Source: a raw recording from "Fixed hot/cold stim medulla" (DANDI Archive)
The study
The authors image calcium by two-photon microscopy in the medulla (hindbrain) of live larval zebrafish while the water flowing past is warmed and cooled, to ask how its neurons represent hot and cold. Optical planes were recorded one after another, each during its own run of the same temperature sequence.

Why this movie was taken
It is one recording of many, not chosen for what it shows: fish 76, 5 days post fertilisation, nac -/-; Elavl3-H2B:GCaMP6s, plane index 0. The indicator sits in neuronal nuclei; each small spot is a nucleus, brighter when its neuron is active. One grey panel, 0-1068 s, 171 frames, each a 6.3 s average of 15 raw frames, so faster events are blurred. Pixels 0.893 µm; 1.3 px smoothing; fixed contrast, gamma 0.75; no motion or bleaching correction; the focus may drift. The field may include neighbouring regions, and the picture may be rotated or mirrored. Approximate water temperature: 24.5 °C at start; cools to 18.9 (29-77 s); back to 24.4 by 103 s; warms in steps to 32.9 (137-221 s), then near 32; cools to 18.5 (310-414 s); warms to 24.7 (496-543 s) and 32.1 (626-661 s); cools to 25.6 (731-806 s) and 18.4 (867-922 s); warms to 28.5 (969-1004 s); cools to 25.1 (1018-1050 s); warms to 30.4 at the end.

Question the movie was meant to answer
Does nuclear fluorescence in this plane change with water temperature or its direction of change, and if so, when and in which parts of the field?

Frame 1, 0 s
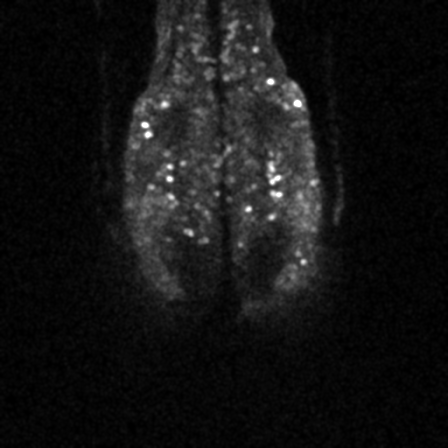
The medulla of this five-day-old zebrafish receives temperature information and helps turn it into swimming commands. In larval zebrafish generally, trigeminal sensory neurons in the head detect water temperature and send axons into the hindbrain, where downstream neurons can encode temperature level, its direction of change, or the movement that follows. Spikes open calcium channels, and calcium reaching the nucleus brightens H2B:GCaMP6s. The nuclear signal rises and decays over seconds, so it reports sustained activity better than single spikes. The coming cooling and warming will test which neurons follow heat, cold or change, and repeated ramps will help separate these from spontaneous activity or drift.

At about 24.5 °C, before the first cooling, the two halves of the brain flank a dark midline and narrow at one end, probably toward the spinal cord. Most nuclei are dim, while a minority shine strongly, including lateral nuclei near that narrowing and loose rows partway between midline and edge on both sides. These rough left-right counterparts suggest matching cell groups. The bright cells may be tonically active, but one frame cannot distinguish that from high indicator expression. Dark patches among the nuclei are probably neuropil, where axons and dendrites meet and nuclei are scarce.

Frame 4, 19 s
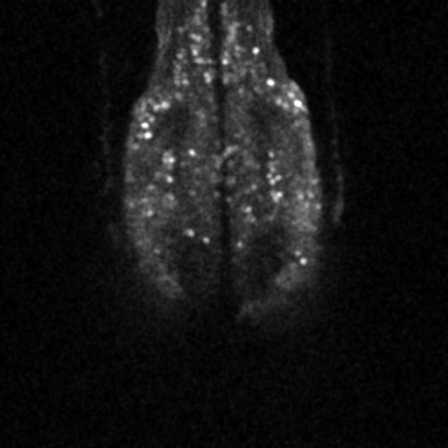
Neurons in the medulla are already changing their activity before any cooling, so these changes cannot be a response to the ramp. With the water still near 24.5 °C, nuclei along both sides of the midline in the narrow, probably spinal end brighten, most clearly by 19 s. Near the narrowing, more nuclei light up beside the bright lateral cells on both sides from about 13 s. Over the same interval, several nuclei in the row on one side fade steadily, while on the other side the row's upper members, nearest the narrowing, gain signal as a lower one dims. A nucleus medial to that row appears by 6 s and stays bright.

Gradual, opposite changes suit calcium building and decaying in different cell groups, probably from spontaneous or movement-related activity, or a reaction to the laser switching on. A small focus shift could also swap nuclei in and out, although the tissue outline barely moves. This restless baseline means that temperature tuning must be judged by repetition across ramps.

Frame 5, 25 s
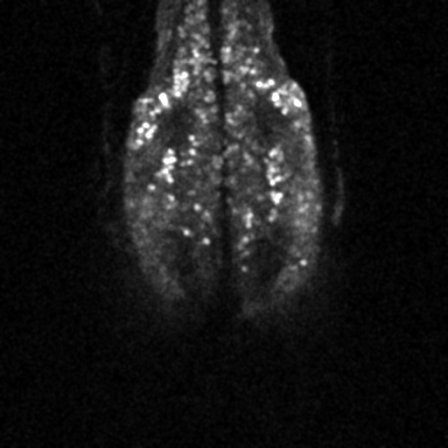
Neurons on both sides of the medulla become active together, in the largest change so far. By 25 s, lateral nuclei near the narrowing brighten strongly on both sides, both intermediate rows fill in with more bright nuclei, and a compact cluster lights up at the narrowing on one side. The earlier fading in one row has therefore reversed. Paired groups rising within one frame suggest a shared drive, probably a swim or struggle, or a change in arousal. In other larval zebrafish recordings, movement recruits many hindbrain neurons at once.

Cooling starts near 29 s, so this averaged frame may include its first moments, but a cold response this early and this broad is uncertain. A few nuclei toward the wide end dim and the faint tissue there changes slightly, so a small movement or focus shift may contribute. Landmark nuclei stay in place, however, which argues against it explaining the whole rise. If cold drives these groups, they should brighten again in later coolings.

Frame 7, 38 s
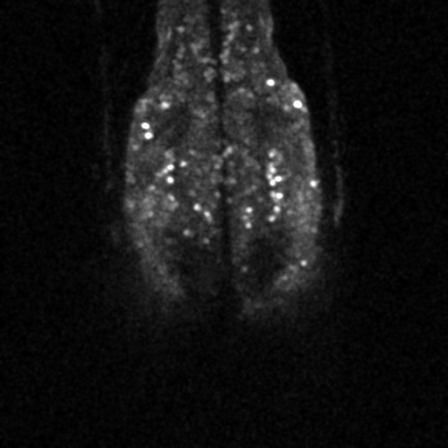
The burst of shared activity is dying away even as cooling begins, which weakens the idea that cold drove it. The compact cluster at the narrowing loses most of its signal by 31 s and blends into its surroundings by 38 s. The lateral groups on both sides shrink to a few bright nuclei, and the nuclei beside the midline toward the spinal end also dim. A steep first drop followed by a smaller one suits calcium clearing and slow GCaMP6s decay after a brief drive, probably a movement or arousal event. Cooling could also be actively suppressing these cells, which later ramps can test.

The intermediate rows fade less, and one stays bright along most of its length, so its neurons probably keep firing or express more indicator. Against the general decline, a nucleus at the lateral edge on that side brightens by 38 s. It is a candidate cold-responsive cell, but one rise is not proof.

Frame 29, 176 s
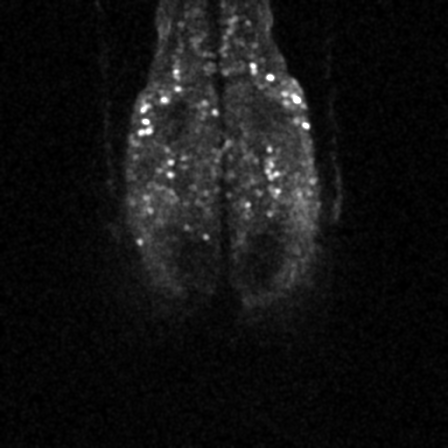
Two neuron populations now behave differently with temperature. During the first cooling, the intermediate rows on both sides strengthen, peaking near 75 s as the water reaches its coldest, joined by medial nuclei toward the wide end. With the water back near 24.4 °C by 107 s, most of these dim, and the rows are faintest at 151 s, early in warming. That suits neurons driven by cold, possibly through trigeminal input. A cluster at the narrowing also builds from about 57 s, peaks at 75-82 s and fades with rewarming. It lies on the opposite side from the compact cluster of 25 s, so it is a separate group, perhaps also recruited by cold.

At 157 s, near 28.5 °C, both rows, both lateral groups and nuclei at the narrowing flare together within one frame, in nearly the pattern seen at 25 s. The same ensemble firing at baseline and during warming suggests a shared motor or arousal drive that heat may have provoked. The lateral groups are still intense at 176 s, as the water slips back toward 28 °C, while the rows have partly faded.

The lateral-edge nucleus I called cold-responsive fades during cooling and returns at 107 s, so that suggestion fails. The tissue shifts slightly, but persistent landmark nuclei argue against drift alone.

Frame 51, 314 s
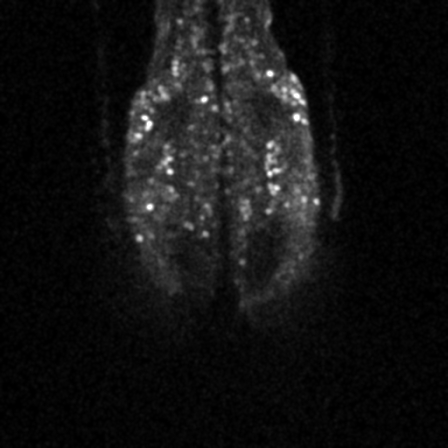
Neurons in the lateral groups near the narrowing stay active through the heat. On both sides, the few intense nuclei at 176 s give way by 201 s to a denser set of moderately bright ones, which persists to 314 s, long after the temperature has levelled off near 32 °C. Such persistence suits a response to temperature level better than to warming itself, though sustained arousal could look similar. The tissue shifts slightly between 176 and 201 s, so some of this change in membership may come from a new focal plane.

The intermediate rows dim while the water slips back to about 28 °C, are faintest at 195-201 s, recover by 207-214 s as warming resumes, and stay bright on both sides while the water is hot. This supports heat drive and weakens my suggestion that cold alone drives them; they may respond to both extremes or to the animal's state.

Toward the wide end, a short group beside the midline peaks at 207-226 s, then fades, possibly an adapting response. At 308 s, in the frame that spans the start of cooling, the lateral groups, one row and nuclei at the narrowing flare together for a third time, and the remainder at 314 s is its decay. The water is still near 32 °C, so cold cannot explain it; a movement, arousal or the onset of cooling could.

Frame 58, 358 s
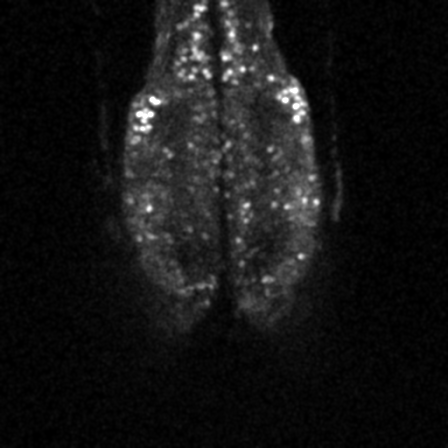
Cooling from 32 °C brings a broad switch in which neurons are bright. Nuclei on both sides of the midline toward the spinal end begin brightening by 320 s, are strong by 339 s and stay bright at 358 s. Both intermediate rows fade over the same period, from 320 s, and are nearly gone by 339 s. Sustained bilateral signal suits neurons driven by falling temperature or by prolonged motor activity, while the rows may lose a heat-dependent drive.

The lateral groups near the narrowing sharpen into intense nuclei by 339 s instead of fading. This undercuts my heat-level reading of them; they may respond to temperature change in either direction, or to arousal.

Focus is a serious rival explanation. New tissue and nuclei appear at the wide end, clearly by 346 s, so the plane has shifted and could have replaced the rows with other cells. If temperature itself moves the sample, even repetition across ramps could mislead.

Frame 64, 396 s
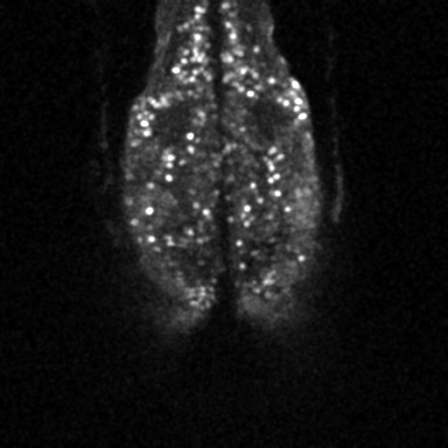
Neurons of the intermediate rows come back as the water passes from the mid-20s toward 20 °C. A few nuclei brighten on both sides by 364 s; more join through 377-383 s, and both rows stay strong at 396 s. This staggered bilateral recruitment suits cells with different cold thresholds better than one brief movement. The rows were also bright in the first cooling, so cold drive regains support; because they were bright in heat and dim at intermediate temperatures on both passes, they may respond to both extremes.

The lateral groups near the narrowing lose intensity from about 371 s although cooling continues, probably by adaptation or loss of warm-side drive. Nuclei just medial to one group instead brighten from 377 s, while those beside the midline toward the spinal end stay active.

Focus remains a rival: nuclei also emerge at the wide end and the tissue shifts slightly, so the rows may partly be returning to the plane.

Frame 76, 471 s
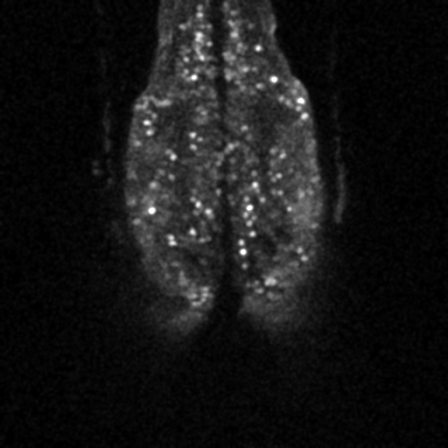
Many medullary neurons lose activity while the water stays cold. Both intermediate rows are strongest around 408-421 s, as cooling ends near 18.5 °C, then fade from 433 s and are weak by 471 s, before rewarming. The rows therefore don't simply report cold level, as I had suggested; a response to cooling within the cold range that then adapts fits better. Nuclei beside the midline toward the spinal end and the lateral groups near the narrowing also dim gradually, so waning arousal or general depression of firing by cold could contribute.

The decline is selective. On one side, a chain of nuclei beside the midline toward the wide end fills in by 408 s and stays bright through 471 s. These neurons are better candidates for sustained cold signalling, and rewarming should silence them. A bright lateral nucleus also persists, which argues against uniform signal loss, but slight tissue displacement leaves focus drift as a partial explanation.

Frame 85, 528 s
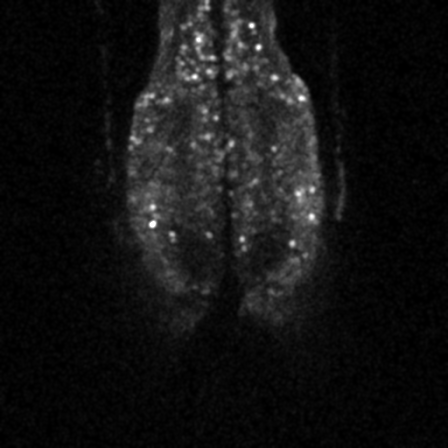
Rewarming quiets the neurons that stayed active in the cold, as I had predicted. The chain beside the midline toward the wide end holds its signal through 490 s, while the water is still near 18.5 °C, and through the first seconds of warming. Medial nuclei across the midline begin to fade by 503 s, the chain's upper members drop sharply by 515 s, and by 528 s little of the chain remains. Loss of cold drive, or inhibition during warming, would explain this, with slow calcium clearance adding a lag.

The last step is less secure. By 528 s nuclei at the wide-end tips disappear, the midline outline changes and new bright nuclei appear near both lateral edges, so the focal plane has probably shifted. The fading at 515 s is better evidence, since neighbouring landmarks remain.

Not every neuron falls silent with the chain. Spinal-end nuclei on one side strengthen from about 484 s, peak near 500 s and are still bright at 515 s. Their rise starts before the water warms at 496 s, so warming did not cause it; spontaneous or state-related drive is likelier. Two lateral nuclei on the chain's side strengthen from about 490 s, also too early to credit to warming. Medial nuclei just inside the narrowing on one side persist through 515 s.

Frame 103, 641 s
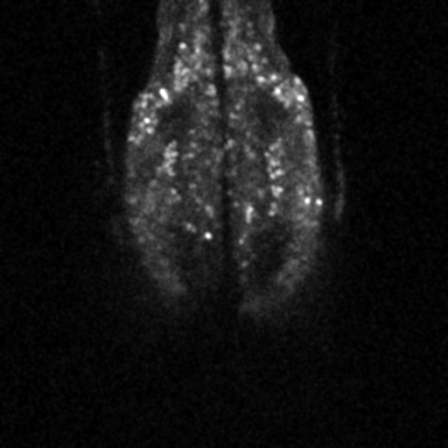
Neurons in the lateral groups near the narrowing become active while the water is held near 24.7 °C. A few nuclei brighten on both sides by 547 s, dense groups form by 584 s, and they persist through 622 s and into the new warming at 641 s. Spinal-end midline nuclei also strengthen in the steady water, from about 572 to 628 s, so cooling is not their only drive. This weakens both the heat-level and the temperature-change readings, because the same temperature at the start lit only a few cells. Slow recovery from cold or rising arousal would fit better.

Shared flares interrupt this build-up. At 559 s, in steady water, both intermediate rows, both lateral groups and nuclei at the narrowing brighten together within one frame, in the pattern of 25, 157 and 308 s; the rows are dim again by 572-578 s. At 641 s the ensemble flares again as renewed warming takes the water toward 28 °C, about where it fired in the first warming. The rise of the rows at 641 s is therefore not clean evidence of heat drive: warming may have provoked a motor or arousal event. In both flares sharp nuclei toward the spinal end blur as the rows appear, so brief movement of the brain or a focal shift may contribute.

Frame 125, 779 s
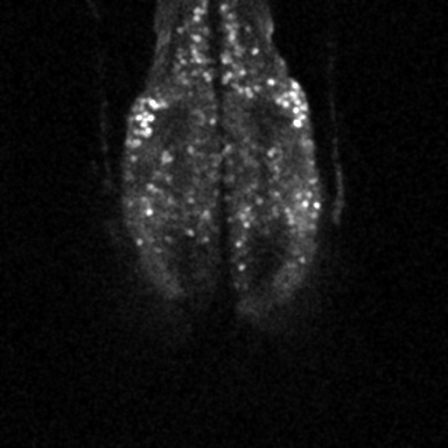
Neurons across the medulla repeat the switch seen when the water first cooled from 32 °C, the best evidence so far that temperature is involved. Both intermediate rows stay bright through the hot plateau and the start of cooling, flare briefly at 767 s together with the lateral groups, then drop at 773 s and are mostly gone by 779-785 s. By a rough estimate they disappear near 28 °C on both coolings, which suits loss of heat drive. Nuclei beside the midline toward the spinal end do the reverse, sharpening from 754 s and bright on both sides by 779 s, as cells excited by cooling would; they also rose in steady water before the last warming, so cooling isn't their only drive. The lateral groups near the narrowing persist in heat and intensify as cooling proceeds, so heat level alone doesn't explain them.

A temperature-linked focus shift could repeat just as faithfully. Two lateral-edge nuclei fade by 666 s and return by 710 s, and others emerge toward the wide end, so some exchange is likely. The coming slow drift from 25.6 to 24.2 °C should help: cells driven by the rate of cooling should fade, while those tracking level should not.

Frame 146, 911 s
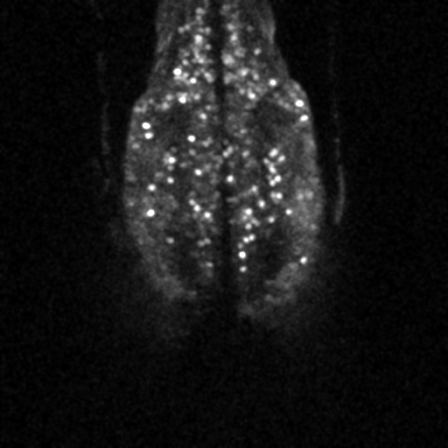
Neurons of the medulla are repeating their response to cooling below the mid-20s, the strongest evidence yet for a cold-driven population. Both intermediate rows stay weak while the water drifts from 25.6 to about 24.2 °C, recover by 892 s at roughly 22 °C and brighten further by 911 s near 20 °C, much as in the earlier cooling. The row on one side recruits far more cells.

Medial nuclei just inside the narrowing act twice. They light up from about 842 s, before this cooling starts, peak at 861 s on one side and near 873 s on the other, and on the first side are nearly silent by 886 s; nuclei there then brighten strongly from 905 s. The first bout cannot be a response to the ramp and is probably spontaneous or state-related, whereas the second fits cold drive.

The slow drift separates other groups. The lateral groups near the narrowing fade between 823 and 842 s and shrink to a few nuclei by 911 s, so they don't encode cold level; an adapting response to the cooling from heat, or falling arousal, fits better. Spinal-end midline nuclei dim only partly, then strengthen again as the water cools past 21 °C, suggesting both sustained and cooling-related drive.

Chains beside the midline toward the wide end sharpen at 842 s, before the second cooling, then strengthen with it, so cold isn't their only influence. Two lateral-edge nuclei vanish at the same time, so a focal shift probably contributes.

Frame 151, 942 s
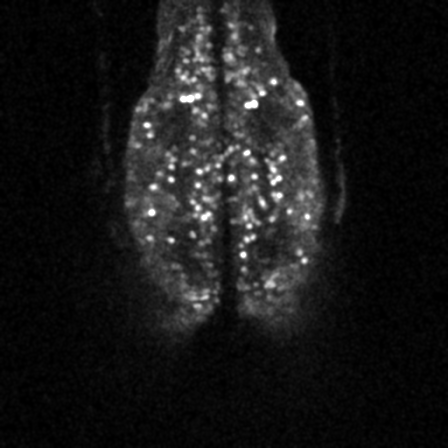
Neurons just inside the narrowing are now strongly active on both sides as the water reaches its coldest and levels off near 18.4 °C. A tight group brightens on one side by 917 s, its counterpart on the other follows by 930 s, and both stay intense at 942 s. A paired response that outlasts the cooling suits cells recruited near the bottom of the cold range, though adaptation may still follow.

The denser intermediate row holds its signal, but the sparser one weakens by 942 s, about 20 s after cooling ended. The earlier cold plateau began to quiet the rows after a similar delay, so this may be the start of the same adaptation. Spinal-end nuclei are brightest around 924 s, as cooling ends, and have lost much of that gain by 942 s, while the midline chains stay active.

Focus limits this reading: tissue and nuclei emerge progressively at the wide-end tips from 917 s, and new lateral-edge nuclei appear by 936-942 s, so these are probably cells entering the plane rather than cold-driven ones.

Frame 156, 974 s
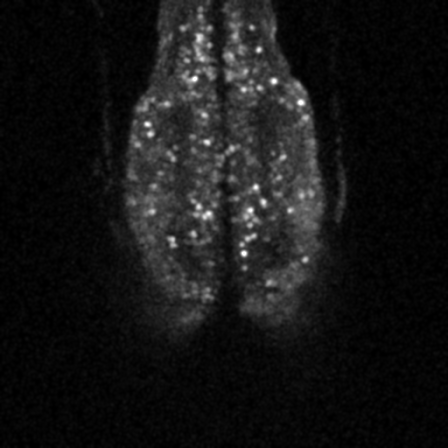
Medullary neurons are adapting to sustained cold. The tight groups just inside the narrowing stay intense on both sides through 949 s, drop together by 955 s and are barely distinguishable by 967 s, before rewarming begins near 969 s. They therefore don't signal cold level; such an abrupt paired loss suits the end of a shared drive, either an adapting cold input or motor activity, followed by calcium clearance. The intermediate rows fade more gradually from 949 s and are weak by 974 s, repeating their decline on the earlier cold plateau, which supports adaptation.

The chains beside the midline toward the wide end remain active, also as before. Last time they faded within about 20 s of warming onset, so the next frames can test whether they carry sustained cold.

Lateral landmark nuclei near the narrowing persist, so a focus shift is unlikely to explain the whole decline. It may still contribute, because a few nuclei near the chains sharpen from 955-961 s as tissue at the wide end dims.

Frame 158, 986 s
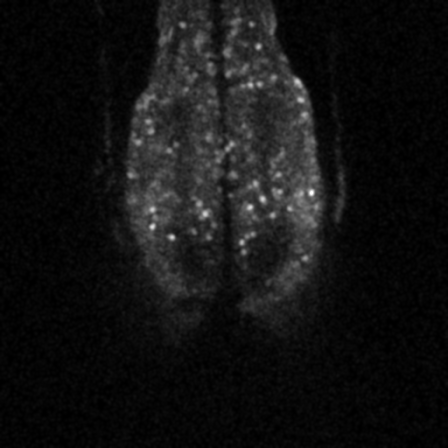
Rewarming quiets neurons across the medulla again, about 17 s into a ramp that is slow at first and then steep, with the water near 22 °C. Nuclei beside the midline at the spinal end lose much of their signal by 980 s and most bright ones on one side are gone by 986 s, as expected if warming removes cold drive or inhibits these cells. The lateral groups near the narrowing dim on both sides too, so the loss is not confined to one cell type.

The midline chains toward the wide end mostly hold at 980 s and weaken by 986 s, though several members remain. This partly repeats their earlier loss on warming, supporting sustained cold drive with slow calcium clearance.

Focus weakens that match: tissue and nuclei fade together at the wide-end tips, the brain slides along its long axis, and single nuclei emerge near both lateral edges by 986 s, as in the earlier rewarming. These could be warming-activated cells, but a repeated temperature-linked shift in plane is at least as likely.

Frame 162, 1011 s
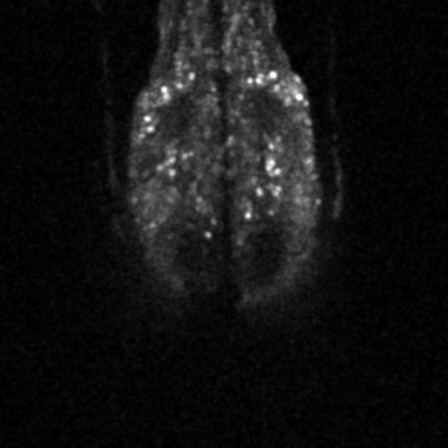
Rewarming recruits the heat-associated neuron groups again, as the water nears 28.5 °C and levels off. The lateral groups near the narrowing brighten abruptly on both sides at 1005 s and intensify by 1011 s, joined by nuclei extending inward across the narrowing. In the first warming they flared about 20 s after the ramp began, here about 36 s, and before the warming at 626 s they were already active, so there is no fixed delay from warming onset. The flares at 157 and 641 s and this rise do all come as the water passes roughly 28 °C, which suits a threshold for heat or for arousal provoked by heat. The intermediate rows reappear faintly at 1005 s and clearly by 1011 s, close to the temperature at which they brightened in the previous warming and, roughly, vanished on both coolings from heat.

Lateral-edge nuclei toward the wide end flare on both sides at 993 s, but most are gone by 1011 s, as transient warming responses or cells crossing the focal plane would be. Sharp spinal-end nuclei give way to streaky tissue at the same time, so a focal shift remains a serious rival. The long midline chain stays dim, consistent with lost cold drive.

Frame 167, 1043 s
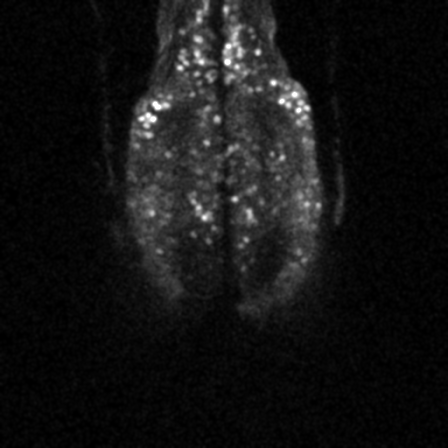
Medullary neurons repeat the switch seen on both earlier coolings from heat, now starting from only about 28.5 °C. Spinal-end midline nuclei reappear on both sides by 1018 s, as cooling begins, and strengthen through 1043 s, while the intermediate rows fade from 1018 s and are largely gone by 1037 s, at roughly 26-27 °C. The lateral groups near the narrowing intensify into dense sets by 1030 s and hold. Three repeats link these groups to cooling from warmth, and the gradual spinal-end rise suits calcium building under sustained drive. Cooling is not the whole story, because spinal-end and lateral nuclei also rose in steady water near 25 °C.

A short midline group toward the wide end stands out on one side at 1024 s, still near 28 °C. It lies across the midline from the long chain that stayed active in the cold, and that chain remains dim, so the cold reading of the chain still stands. Focus remains the main rival: sharp nuclei replace streaky tissue within one frame, right at cooling onset, and lateral-edge nuclei emerge toward the wide end by 1043 s.

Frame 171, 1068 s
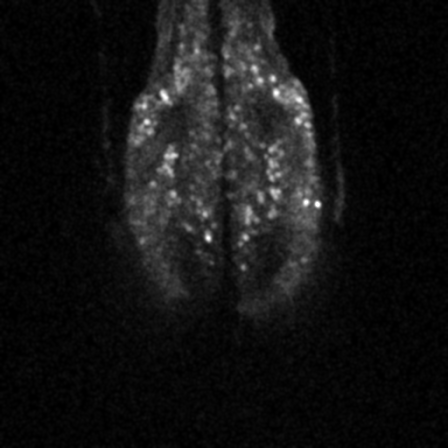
Neurons across the medulla flare together once more as the final warming nears 30 °C. At 1068 s both intermediate rows, nuclei in the lateral groups and a band at the narrowing brighten within one frame, in nearly the same pattern as at 25, 157, 559 and 641 s. A few nuclei in one row had begun to strengthen faintly by 1062 s, but most of the rise is this single step. It therefore suits a shared motor or arousal drive, which heat may provoke, at least as well as heat-tuned rows passing a threshold near 28 °C.

Spinal-end midline nuclei dim through 1062 s, as expected if warming withdraws their drive, and give way to streaky tissue at 1068 s, so brief movement or a focal shift may contribute. The lateral groups near the narrowing stay active with changed membership, so they track neither level nor direction cleanly. Two lateral-edge nuclei on one side brighten by 1062 s and persist, possibly warming-responsive.

Activity in this plane therefore follows temperature repeatedly, most convincingly in the rows at both extremes, but shared flares are laid over it and motion correction is needed to separate tuning from focus.

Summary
In larval zebrafish generally, trigeminal thermosensory neurons drive hindbrain cells that represent temperature, its change and the resulting movement, and medial hindbrain neurons are active during swimming (PMC6134141). Here, nuclear GCaMP6s reports sustained activity in two overlapping patterns. First, one ensemble (intermediate rows, lateral groups and nuclei at the narrowing) flared abruptly at 25, 157, 308, 559, 641 and 1068 s, in water from about 24.5 to 32 °C, so a shared motor or arousal drive is likely. Second, slower changes followed the ramps. The rows were bright in heat (207-314, 647-767 s), lost signal on cooling to intermediate temperatures (339, 779, 1037 s), were bright in cold (57-88, 377-421, 892-942 s), then faded on the two long cold plateaus (433-471, 949-974 s), probably by adaptation. Spinal-end midline nuclei brightened during cooling from warmth (320-358, 754-804, 1018-1043 s), but also at a steady 25 °C (572-628 s). Lateral groups were strongest during cooling from warmth, yet also built up at a steady 24.7 °C. A midline chain toward the wide end stayed active in cold (408-509, 911-974 s) and weakened on rewarming. Focus shifts accompanied many of these changes.

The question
Partly. Fluorescence changes repeatedly with temperature in the rows, spinal-end nuclei, lateral groups and midline chain. The cooling switch recurs three times (339, 779, 1037 s), and the rows brighten in all three coolings into the cold (75, 396, 911 s). Of 191 spots followed, 42% were brighter in colder water (correlation below -0.5), against almost none after shifting the traces in time. In two other fish given similar ramps, overall medullary signal was also high near the coldest points, and by eye one of them had rows that were bright in heat and dim at intermediate temperatures during cooling. No group cleanly encodes level or direction.

The main obstacle is focus. Tissue at the wide-end tips, a guide to the plane, itself follows temperature (correlation -0.71), and the brain slides about 9 µm along its long axis during the recording, so the share of cold-preferring spots is an upper bound. The rows are less exposed: they are bright with that tissue present (408 s) and absent (314 s), and dim in both conditions (471, 860 s). The shared flares are a second confound, because those at 157, 641 and 1068 s came during warming. One plane without full motion correction leaves the tuning of single neurons unproven.

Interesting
1. Most row spots were bright at both thermal extremes and weak between, at the same positions. They could signal departure from a comfortable range, or mix neighbouring hot and cold cells. Confidence is moderate for the pattern, low for single-cell tuning, because the rows also join every shared flare and were bright at 0 s. Volumetric imaging with a calcium-independent nuclear label, tracking single cells, would test this.

2. The same ensemble flared six times. One flare came in steady water (559 s), two in frames that span the start of a cooling (25, 308 s) and three in warming past about 28 °C (157, 641, 1068 s). A swim or struggle that temperature change makes likelier would fit. Confidence is high that the event is shared, low for its cause, since tail movement was not recorded here. Simultaneous tail recording, then paralysis or trigeminal ablation, could separate motor from sensory drive.

3. The tight groups inside the narrowing became intense on both sides by 930 s, then dropped together at 955 s, while the water was still cold; nuclei there had also fired at 842-873 s, before that cooling. Cold may amplify a motor or arousal state that starts and ends by itself. Confidence is low.

4. The lateral groups and spinal-end nuclei brightened at 572-628 s in water about as warm as at the start, when few were active. Thermal history could set their excitability. Confidence is low, since arousal and focus also differ. Reversed or shuffled ramps with constant-temperature controls would test it.

5. In two other planes recorded in this fish, nearly all nuclei brightened within seconds in or just after the heat and stayed bright for minutes, resembling a seizure or spreading depolarization. This plane shows nothing like it, so the animal's state can differ between recordings, and combining planes as one response would be unsafe.

